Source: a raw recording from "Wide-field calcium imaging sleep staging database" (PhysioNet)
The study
A collection of wide-field GCaMP recordings from 12 mice at 16.81 Hz, with each 10 s epoch scored by the authors as wake, NREM, REM or artefact; by its title, it is meant for sleep staging.

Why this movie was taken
It is one of many recordings, not picked for what it shows; this minute was chosen to include a change of state if there was one. It shows the whole dorsal cortex of live mouse Ms6, front apparently up. GCaMP reports calcium; single cells are not resolved. Authors' scores, per 10 s: awake, awake, NREM, awake, NREM, NREM. No stimulus or treatment is mentioned. Mid-grey is baseline, white +1.4%, black -1.4%; outside the brain is black. Contrast is fixed within this movie but differs between movies. The data were processed by the authors, and the whole-brain mean appears to have been removed, so shared slow waves are hidden and regions can look opposed: brightness is relative. The 504 frames cover 0 to 60 s, each the mean of 2 (about 0.12 s apart), enlarged 4-fold. Spatial scale not recorded.

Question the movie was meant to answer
Does the pattern of cortical calcium activity differ between epochs scored awake and NREM, and if so, where and how?

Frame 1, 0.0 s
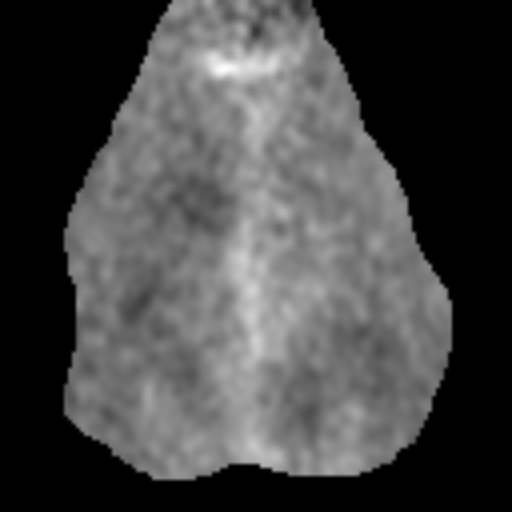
This is the dorsal cortex of a living mouse: two hemispheres with frontal and motor areas toward the nose, somatosensory areas in the middle and to the sides, and retrosplenial and visual areas behind. When neurons fire, calcium enters them and GCaMP brightens, so each patch sums spiking and dendritic input from many cells, smoothed by the sensor's slow kinetics. Callosal axons and shared thalamic input normally tie matching areas of the two hemispheres together. In other work, waking cortex shows regional activity linked to movement and sensation, whereas in NREM neurons alternate between firing and silence, as slow waves that often travel across cortex. The recording asks whether that shift is visible here; with the global mean removed, only differences between regions can show it.

The authors score this epoch as awake, and the cortex fits that weakly: most areas sit near baseline with fine mottling, and no broad wave is present. One hemisphere has a modestly less active patch beside the midline, probably in motor or limb somatosensory cortex, without an equal partner opposite. The bright midline and frontal bar follow the likely course of large venous sinuses, so they may reflect blood rather than neurons. A single frame cannot establish the state.

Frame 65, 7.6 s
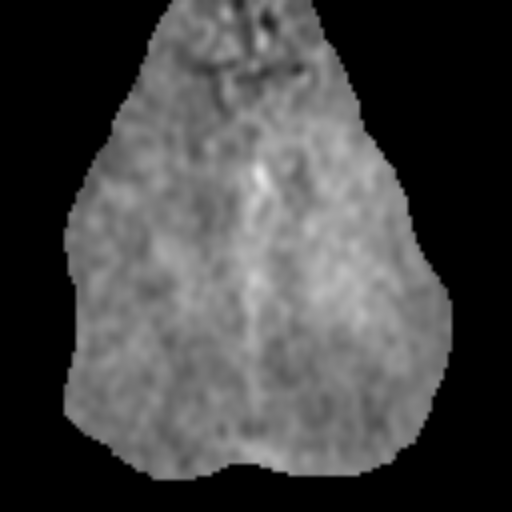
Cortical activity is shifting between regions within seconds rather than settling into one repeated pattern, which fits the authors' awake score but does not prove it. Around 1.3 s the anterolateral areas of both hemispheres, probably motor and face somatosensory cortex, were relatively more active than the medial and posterior cortex, and this near-symmetry suggests shared callosal or thalamic drive. The clearest rise came at 4.5 to 4.9 s in frontal-motor cortex, about twice as strong in one hemisphere (0.5% against 0.25%). By 5.2 s that lead was gone and the weaker relative activity lay farther back, in central and lateral areas; it had largely flattened at 6.3 s. Now the probable somatosensory cortex of one hemisphere, opposite the earlier quiet patch, is modestly more active than its partner. Movement or whisker input could do this, but no behaviour is recorded. Posterior, probably visual, cortex on that side often sits low, partly perhaps because mean removal lowers it when other areas rise.

The frontal bar has turned from bright to dark with thin, vessel-like branches, which strengthens the blood or brain-motion reading. No travelling slow wave is visible.

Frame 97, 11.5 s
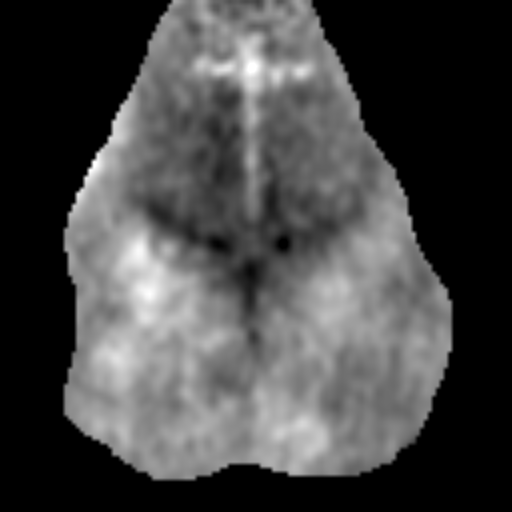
The cortex has switched quickly to a front-back split. A weak rise in probable somatosensory cortex was building by 9.5 s; at 9.9 s frontal and motor areas of both hemispheres fall and somatosensory-parietal cortex rises, and the contrast is greatest by 10.0 s. The posterior rise was fairly symmetric at 10.9 s, as shared thalamic or callosal drive would predict. By 11.5 s it is patchier, stronger laterally in one hemisphere and, in the other, near the midline in probable visual cortex.

Not all of this is neuronal. The midline along the likely sagittal sinus begins to flare at 9.8 s, just before the split, and shrinks from 10.1 s; its posterior part is now dark. The new dark arcs meeting at the midline resemble the skull's coronal suture, and from 11.2 s the lateral frontal edge of one hemisphere brightens, as a shift of the brain would produce. A body movement is therefore a strong alternative. The split starts before the 10 s scoring boundary and grows smoothly across it, so separate processing of epochs does not explain it. With the mean removed, low frontal signal need not mean silence. The authors still score this epoch awake, so the split alone does not indicate NREM.

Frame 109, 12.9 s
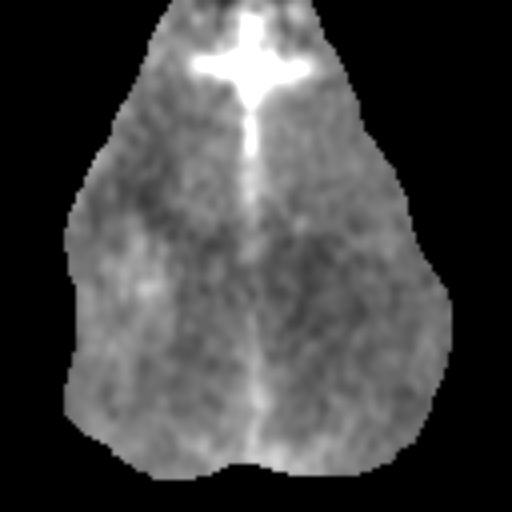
The cortex is leaving the front-back split, with the two hemispheres recovering at different times. The frontal-motor cortex of one hemisphere returns close to baseline by about 12.4 to 12.6 s. Its partner stays low for longer, as does the dark arc behind it, which has nearly faded by 12.9 s. The arc stays in place as it weakens, so this looks less like a travelling slow wave and more like a fixed anatomical boundary, with brain or blood settling after a movement. A thin vessel-like line behind it at 12.4 to 12.6 s agrees. The lateral somatosensory patch on the slower side outlasts the wider posterior rise, so it may be local neuronal activity, while medial parietal cortex opposite is now relatively low.

The sagittal sinus and its frontal branches brighten past the display limit over about a second, and the posterior midline reverses from dark to bright. This is probably a vascular change, perhaps less light absorbed by blood. The epoch is still scored awake, and nothing here clearly signals NREM.

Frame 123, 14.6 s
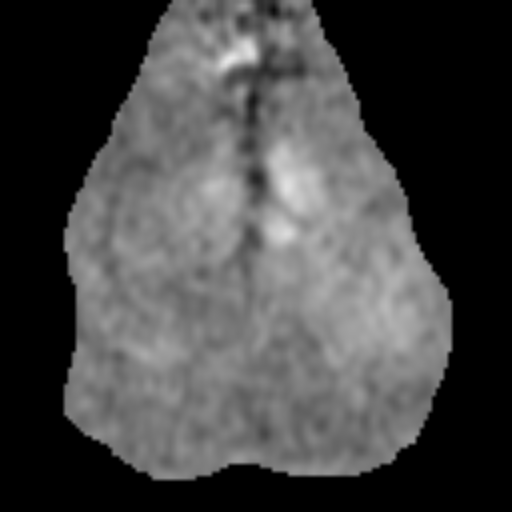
The front-back split has ended, and the cortex now shows brief local activity that is hard to explain by blood or movement of the brain alone. At 13.5 s a small patch of probable hindlimb or trunk somatosensory cortex, or adjoining posterior parietal cortex, switches on within about 0.12 s in one hemisphere. It peaks at 13.6 s (about 0.9%) as a compact spot with no equal partner opposite, holds at 13.7 s, and has lost its focus by 13.8 s; by 13.9 to 14.0 s weaker activity spans that hemisphere's lateral and frontal cortex. That focal, one-sided start suggests local input, perhaps from a limb or the trunk.

By 14.3 s medial, probably motor, cortex is active in both hemispheres, as callosal coupling would allow; by 14.6 s it is stronger on the side of the earlier spot. Sensory areas do recruit motor cortex in other work, but within tens of milliseconds, so this slower order may instead reflect an unrecorded movement.

The sagittal sinus reverses from bright to dark, and a thin line, probably a vessel, divides the stronger patch. Local, shifting activity fits the awake score without proving it.

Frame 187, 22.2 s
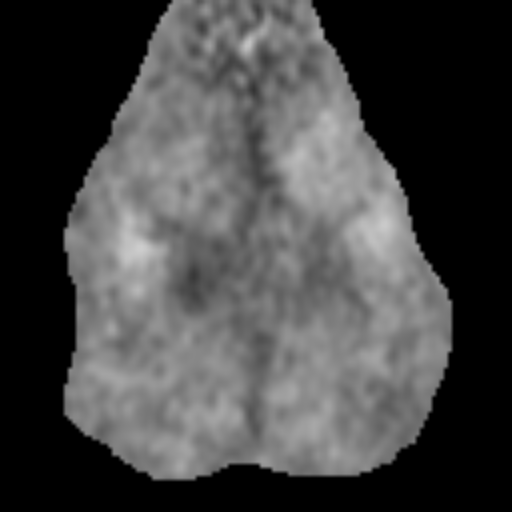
The cortex passes through a broad activation, settles, and then, early in the first epoch scored NREM (from 20 s), makes an abrupt bilateral swing. From 14.9 s motor, somatosensory and parietal areas of both hemispheres become strongly active, more so on the side that led at 14.6 s, while visual cortex on that side is relatively low; the activity is strong from 15.3 to 16.3 s, weakens by 17.1 s and has largely gone by 18.4 s. An arousal or movement could do this, but neither is recorded. The sinus and branching veins darken with the rise and are darkest at 15.6 to 16.3 s, just after the first cortical peak. Added absorption by blood following the activity could do this; vessels hold no GCaMP neurons, so mean removal could also push them down.

By 19.7 s, before the score changes, medial parietal cortex is relatively low on both sides. At 21.3 s frontal-motor cortex falls and somatosensory-parietal cortex rises bilaterally within about 0.12 s, one of the fastest changes so far. By 21.6 s paired limb somatosensory areas are low while visual cortex stays high, and by 22.2 s lateral, probably face or whisker somatosensory, cortex is active on both sides and motor cortex has recovered. A slow wave's active phase ending later toward the back could produce this order; one event cannot show it.

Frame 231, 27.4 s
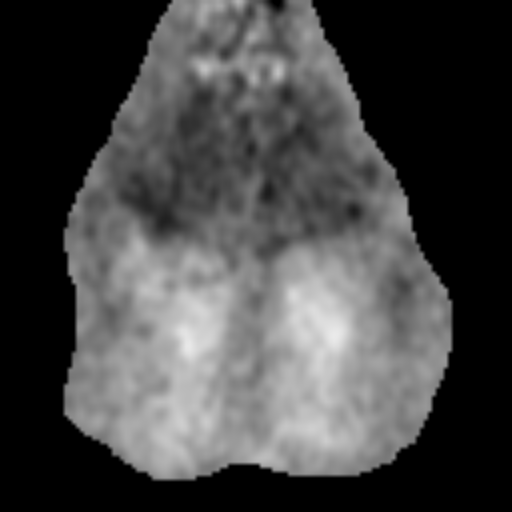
The cortex now swings repeatedly between front and back, more bilaterally than in most awake-scored frames, as NREM slow waves could produce. Frontal-motor cortex first dips sharply at 22.8 s, with parietal-visual cortex high on both sides, and dips again near 23.3, 23.9 and 24.4 s. The contrast vanishes at 24.8 to 24.9 s and returns strongly at 25.2 to 25.8 s. At 26.2 to 26.4 s paired motor patches have recovered, yet within about a quarter of a second before 27.3 s frontal cortex falls again and parietal cortex becomes high on both sides, the strongest contrast so far. The early dips are about half a second apart and later ones are a second or more apart, so the sequence is irregular rather than a steady rhythm. Frontal neurons may be entering deeper silent phases; mean removal would then make less-silenced posterior areas look active.

A similar split appeared in the epoch scored awake, so it is not specific to NREM; what differs here is how often it recurs. The front-back border again follows the suture-like arc, so a repeated blood or brain-motion contribution remains possible, though the sagittal sinus does not flare with each dip.

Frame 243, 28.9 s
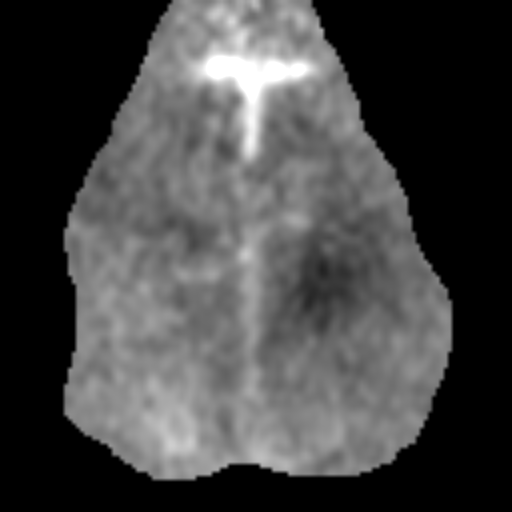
The cortex lets the front-back split dissolve unevenly, leaving a quiet patch in the somatosensory-parietal cortex of one hemisphere. Frontal-motor cortex stays relatively low on both sides until 28.3 s, while the paired parietal highs fade and one hemisphere's visual cortex briefly rises at 28.2 s. By 28.4 s medial motor cortex on that side recovers, with a low band just behind it; between 28.6 and 28.9 s the low shifts back into probable somatosensory-parietal cortex, where activity was high at 27.4 s. A silent phase moving backward is one reading. However, the low moves only about a tenth of the cortical length in that time, whereas slow waves in sedated mice take about 130 ms on average from somatosensory to visual cortex (PMC9722264). Frontal recovery followed by a separate local parietal dip fits at least as well. The opposite hemisphere lacks an equal patch, and its dark arc fades in place.

The sagittal sinus brightens from 27.9 s and peaks at about 28.9 s, some 1.5 s after the deepest frontal low at 27.3 s. In NREM mice blood volume follows spiking by about 1.2 s (PMC7758068), so less blood absorbing light after quiet frontal cortex is a good explanation. A hidden whole-cortex fall lifting the vessels through mean removal is another.

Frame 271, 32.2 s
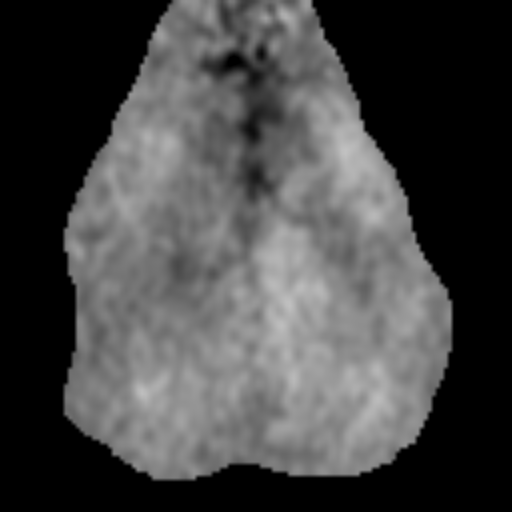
The cortex first holds, then abruptly ends, the one-sided parietal low, and makes two more brief swings around the return to an awake score at 30 s. The low patch stays where it was and is deepest at 29.2 s, below -1% at its centre; it is still present at 29.6 s, while visual cortex is relatively active on both sides. Within about 0.12 s, by 29.7 s, parietal cortex is relatively high in both hemispheres, and by 29.9 s frontal-motor cortex is low. By 30.5 s parietal cortex is low again, more so on the side of the earlier patch, and frontal cortex has recovered. This repeated dip in the same place, now without the strong frontal sinus flare, favours a local neuronal silent phase that stays put rather than a wave passing through. The swing spans the scoring boundary, so the cortex does not visibly switch at 30 s.

Regional contrast is weak from 31.1 to 31.6 s. At 31.7 to 31.8 s visual and parietal cortex rise on both sides while frontal cortex falls, for only about a quarter of a second. By 32.2 s lateral frontal and medial parietal areas are relatively active as the sinus darkens deeply. Arousal with a whole-cortex rise could cause this, but added blood absorption could also darken the sinus.

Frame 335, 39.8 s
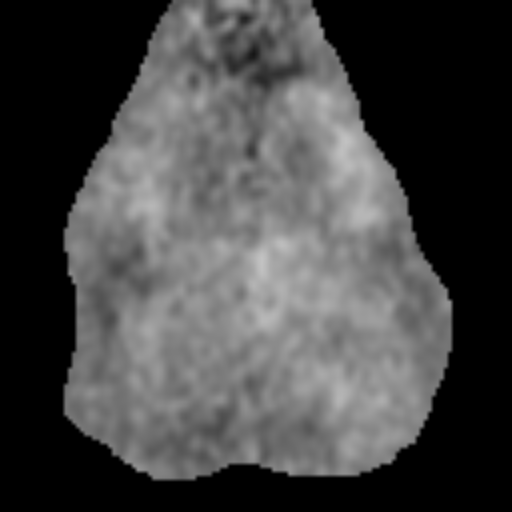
The cortex keeps making regional swings throughout this awake-scored epoch, so the calm near 31 s was only a lull. At 33.8 s parietal cortex rises mainly in one hemisphere, which keeps a central lead to about 34.1 s. At 35.0 to 35.7 s paired medial motor patches are active while parietal cortex is low on both sides; within about a quarter of a second this reverses, and by 35.9 s medial parietal cortex, probably with adjoining hindlimb areas, is active bilaterally and lateral somatosensory cortex low. The near-symmetry suggests shared callosal or thalamic drive.

By 37.3 s one hemisphere's somatosensory-parietal cortex has dropped, but from 38.1 s much of it, together with more medial cortex, becomes strongly active, with a weaker rise opposite, most clearly at 38.4 to 38.7 s. The sagittal sinus, only slightly bright at 37.3 s, is a deeply dark T by 38.1 s, before the parietal peak. A hidden whole-cortex rise, as in an arousal or a slow wave's active phase, could push it down, and blood or movement could also contribute. Drowsiness within this epoch is possible, since one score covers 10 s.

By 39.8 s the contrast has weakened, leaving anterolateral, probably motor and face, areas modestly active on both sides. These swings resemble those of NREM-scored epochs but are smaller.

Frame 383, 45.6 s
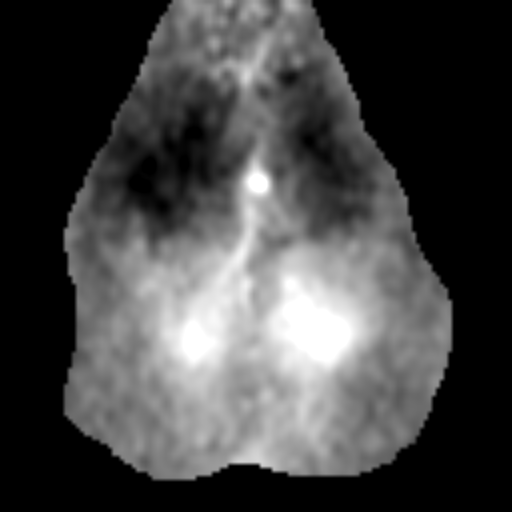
In this NREM-scored epoch, which began at 40 s, the cortex alternates between front and back and ends with the strongest contrast of the movie so far, consistent with a large slow wave. From 40.2 to 42.2 s medial and posterior cortex is relatively active while frontal cortex is low, deepest at about 41.7 s. This flattens by 42.5 s and reverses abruptly at 43.2 s, when paired medial motor patches rise and parietal cortex falls on both sides within about 0.12 s; by 43.7 s anterolateral motor and face areas lead, and by 44.6 s only weak medial motor patches stand out. From 45.0 s frontal-motor cortex falls as parietal-visual cortex rises, and between 45.4 and 45.6 s the contrast doubles in one step. Frontal-motor cortex is now about 1% low bilaterally, while the centres of paired parietal areas exceed the display limit.

The frontal fall may be a deep silent phase, with parietal cortex still active or falling less. However, a midline flare with a dark posterior midline appears at 45.4 s, just before the step, the same order as at 9.9 s in the awake-scored epoch. Movement therefore probably contributes to the sudden deepening, though it less easily explains the paired parietal patches or the frontal fall already present at 45.0 s. The sinus was dark in the first split and is not in this one, so blood or the hidden mean probably differed.

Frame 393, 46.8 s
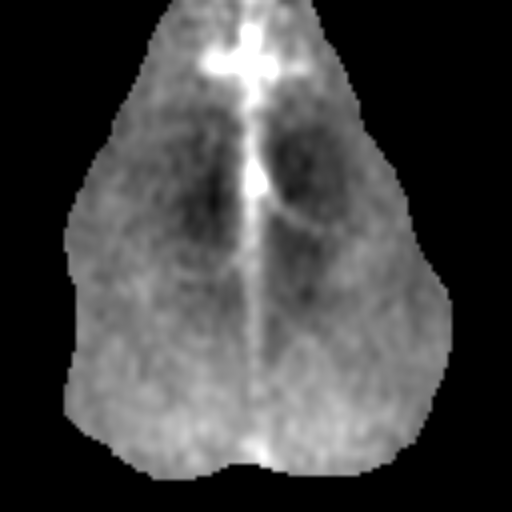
The cortex ends its posterior active phase over about a second while medial motor cortex stays quiet, so the low zone widens backward rather than travelling. The paired parietal highs fade steadily from 45.8 s, become oblique lateral bands by 46.2 to 46.4 s, and reach or fall below baseline near 46.6 s, first and more deeply in one hemisphere. By 46.8 s lateral frontal areas have partly recovered, while the low zone holds in medial motor cortex and extends into medial parietal cortex, again more so in that hemisphere. It crosses the suture-like arc, so a fixed boundary explains it less well. A decaying calcium signal after a parietal burst, above a lasting motor low, would give the same appearance; slow waves usually cross mouse cortex far faster than this. Bilateral quieting still fits the NREM score.

The midline spot dims for about a tenth of a second at 45.7 s, then flares again between 45.9 and 46.2 s while the split persists, which suggests brief movement or blood as well as cortical activity. The sagittal sinus and its frontal branches brighten strongly only from about 46.5 s, roughly a second after the deepest frontal low. That delay is close to the 1.2 s by which blood volume follows spiking in NREM mice (PMC7758068), so reduced blood absorption is likely, though a hidden whole-cortex fall could contribute.

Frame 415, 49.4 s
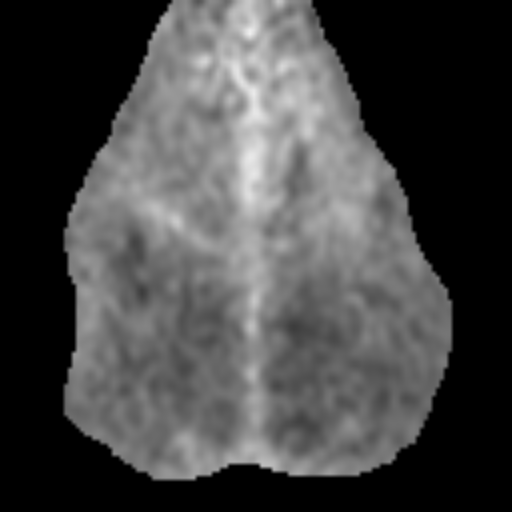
The cortex comes out of its large frontal fall in steps. Medial motor cortex is still low on both sides at 47.2 s and deepens again by 47.6 s, reaching into medial parietal cortex on one side, so at least two dips probably overlap. Contrast then collapses by 48.1 s. By 48.5 s frontal areas have largely recovered while parietal cortex is modestly low, more so in that same hemisphere. After near-flattening at 48.9 s, parietal and visual areas are again mildly low on both sides. Slow waves usually cross mouse cortex in a fraction of a second, so this two-second sequence more likely reflects successive waves or a slower blood signal.

The sagittal sinus fades as regional contrast falls. A flare along one lateral frontal edge at 47.4 to 47.6 s suggests movement, which may have contributed to that second dip; the same edge flared at 11.2 to 11.7 s. From 45.4 to 48.2 s the cortical maps also run through much the same order as from 9.9 to 12.8 s, in the awake-scored epoch: midline flare, front-back split, sinus flare, edge flare and patchy recovery. The two may therefore be one kind of event, perhaps a brief movement or microarousal with its blood response, seen under both scores. Recurrent dips fit the NREM score without proving it.

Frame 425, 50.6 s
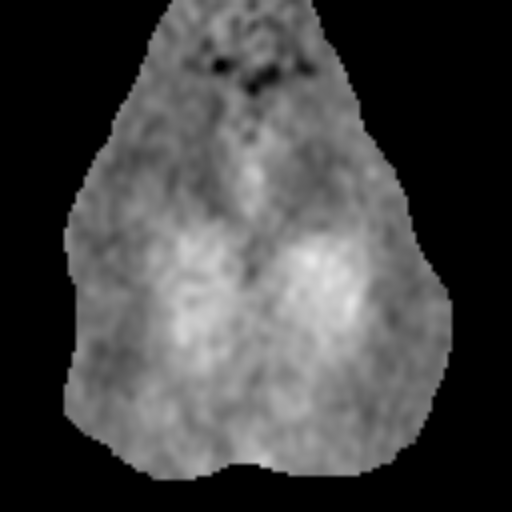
The cortex alternates quickly between back and front before settling into a bilateral parietal active phase. Parietal and visual areas are still mildly low on both sides at 49.7 s. At 50.0 s posterior cortex is relatively high and frontal cortex low; by 50.2 s this has reversed, with medial motor cortex and a band along the suture-like arcs relatively active and posterior cortex low. Somatosensory-parietal cortex then rises, first in one hemisphere at 50.3 s and in both by 50.6 s, while frontal-motor cortex falls; callosal spread could explain the lag, as could uneven thalamic drive. Two reversals within about 0.6 s suggest successive short active phases rather than one wave moving backward, and the 0.4 s between the motor and the full parietal rise is slower than the roughly 130 ms slow waves need from somatosensory to visual cortex in sedated mice (PMC9722264).

The frontal sinus is already dark at 50.0 s and darkest at 50.3 s, before the parietal peak. Blood following the mild frontal activity of the past second could do this, as could a hidden whole-cortex rise. The changes just before and after the 50 s scoring boundary are as large as the change across it, so separate processing of epochs need not be invoked. The alternation fits the NREM score, but the arcs again follow a fixed boundary.

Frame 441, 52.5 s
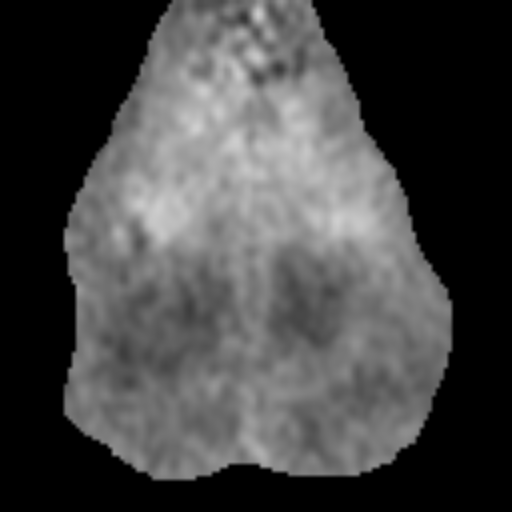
The cortex reverses its front-back balance within about a second, probably as parietal neurons leave an active phase while frontal neurons enter or prolong theirs. The paired parietal highs halve within about 0.12 s, by 50.7 s, and are nearly gone in one hemisphere at 50.9 s and in both by 51.2 s, when medial motor cortex stands out. The frontal sinus is already past its darkest and keeps fading, so it gives no sign that the rest of the cortex is still rising; a simple end to parietal activity is the more direct reading. By 51.5 s frontal-motor cortex is relatively active on both sides, and the same parietal areas are low.

The sinus keeps fading while the parietal lows persist and deepen, first more in one hemisphere, then in both by 52.5 s. Parietal neurons are therefore probably quieting, while paired lateral patches, perhaps forelimb or face sensorimotor cortex, stay active. The lows stay largely in place for a second, so this looks like a standing bilateral alternation rather than travel. It fits NREM, but slow blood changes could prolong the dip.

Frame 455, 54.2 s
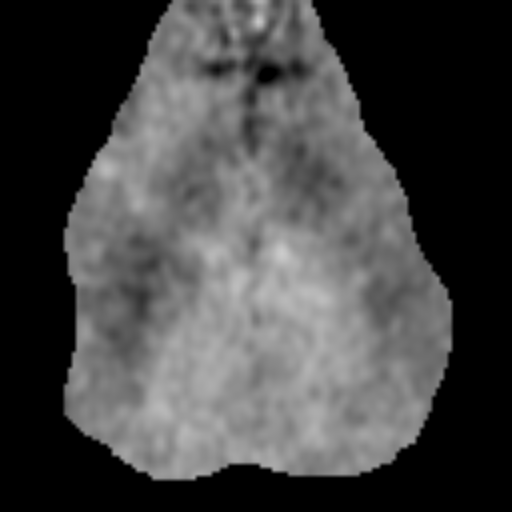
The posterior cortex probably enters a new active phase, reversing the front-back balance in about 0.6 s after a long standoff. Frontal-motor areas stay relatively active and parietal-visual areas low on both sides, most clearly at 52.6 and again at 53.3 s, with the border along the suture-like arc. Small paired dips appear in medial motor cortex by 53.8 s. By 53.9 s the contrast collapses as cortex beside the midline behind the arc, and one hemisphere's lateral parietal cortex, rise. By 54.2 s medial parietal, retrosplenial and visual cortex are active bilaterally, while medial motor and lateral somatosensory areas are low.

The sinus starts to darken at 53.2 s, while frontal cortex leads and before the posterior rise, and is a dark T by 54.0 s. The posterior phase therefore did not start the darkening; more blood after the long frontal activity could do so, though a hidden whole-cortex rise may add to it.

The parietal low lasted about 2.4 s, whereas single silent phases usually last a few hundred milliseconds in other work. My account of parietal neurons simply quieting therefore looks too simple: repeated waves, slow blood signals or sustained frontal activity may have prolonged it. Bilateral alternation still fits the NREM score.

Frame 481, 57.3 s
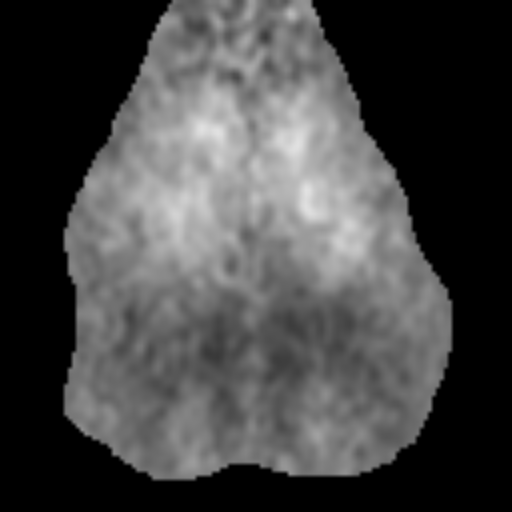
The cortex completes another back-to-front exchange, first as a contracting posterior active phase, then as a separate frontal one. The posterior lead of 54.2 s lapses briefly at 54.3 to 54.5 s; then parietal-visual activity surges at 54.6 s, parietal cortex more in one hemisphere, and frontal-motor cortex falls. Visual cortex reaches about 0.9 to 1% at 54.8 s. By 55.2 s the parietal part has dropped while visual cortex stays relatively active on both sides until about 55.5 s, as an active phase ending later toward the back would produce. Parietal cortex then dips on both sides at 55.9 s, and contrast is weak by 56.2 s apart from small visual patches and a retrosplenial low. Motor and adjoining limb somatosensory cortex next rises, first as a patch at 56.4 s in the hemisphere that led at 54.6 s and in both by 57.3 s, as parietal-retrosplenial cortex falls; callosal recruitment could explain the lag.

The front-back border now lies behind the suture-like arc, so a fixed boundary explains this swing poorly. The sinus fades from deep to near neutral even as the new split grows, so blood does not simply mirror the cortical pattern. Seconds-long alternation fits the NREM score, but is slow for individual delta waves.

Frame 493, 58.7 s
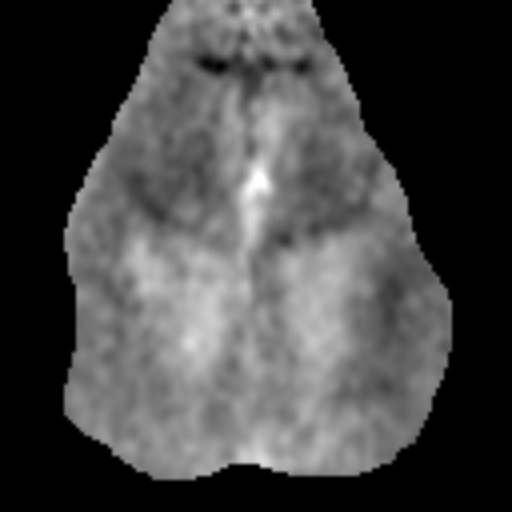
The cortex holds a frontal active phase for about a second, then drops it and flips abruptly to a suture-bounded split. By 57.7 s the activity has narrowed to anterolateral motor areas; its lead flickers between hemispheres, but it is strong again at 58.3 s with parietal cortex low, and collapses by 58.4 s, leaving retrosplenial-visual and lateral lows. Within another 0.3 s frontal-motor cortex is low on both sides and paired parietal areas are high. A new posterior active phase could do this, and the lateral low in one hemisphere, already present at 58.4 s, is probably neuronal.

However, an intense midline flare with a dark posterior midline comes first, at 58.6 s, and sharp dark arcs follow at 58.7 s. That is the order seen at 9.9 s under an awake score and at 45.4 s under a NREM score, so brief movement of brain or blood probably contributes strongly to all three. Here the frontal sinus had been darkening since 58.0 s, flips bright with the flare and dark again within about 0.12 s, too fast for blood volume alone. Despite the NREM score, this single split does not distinguish the states.

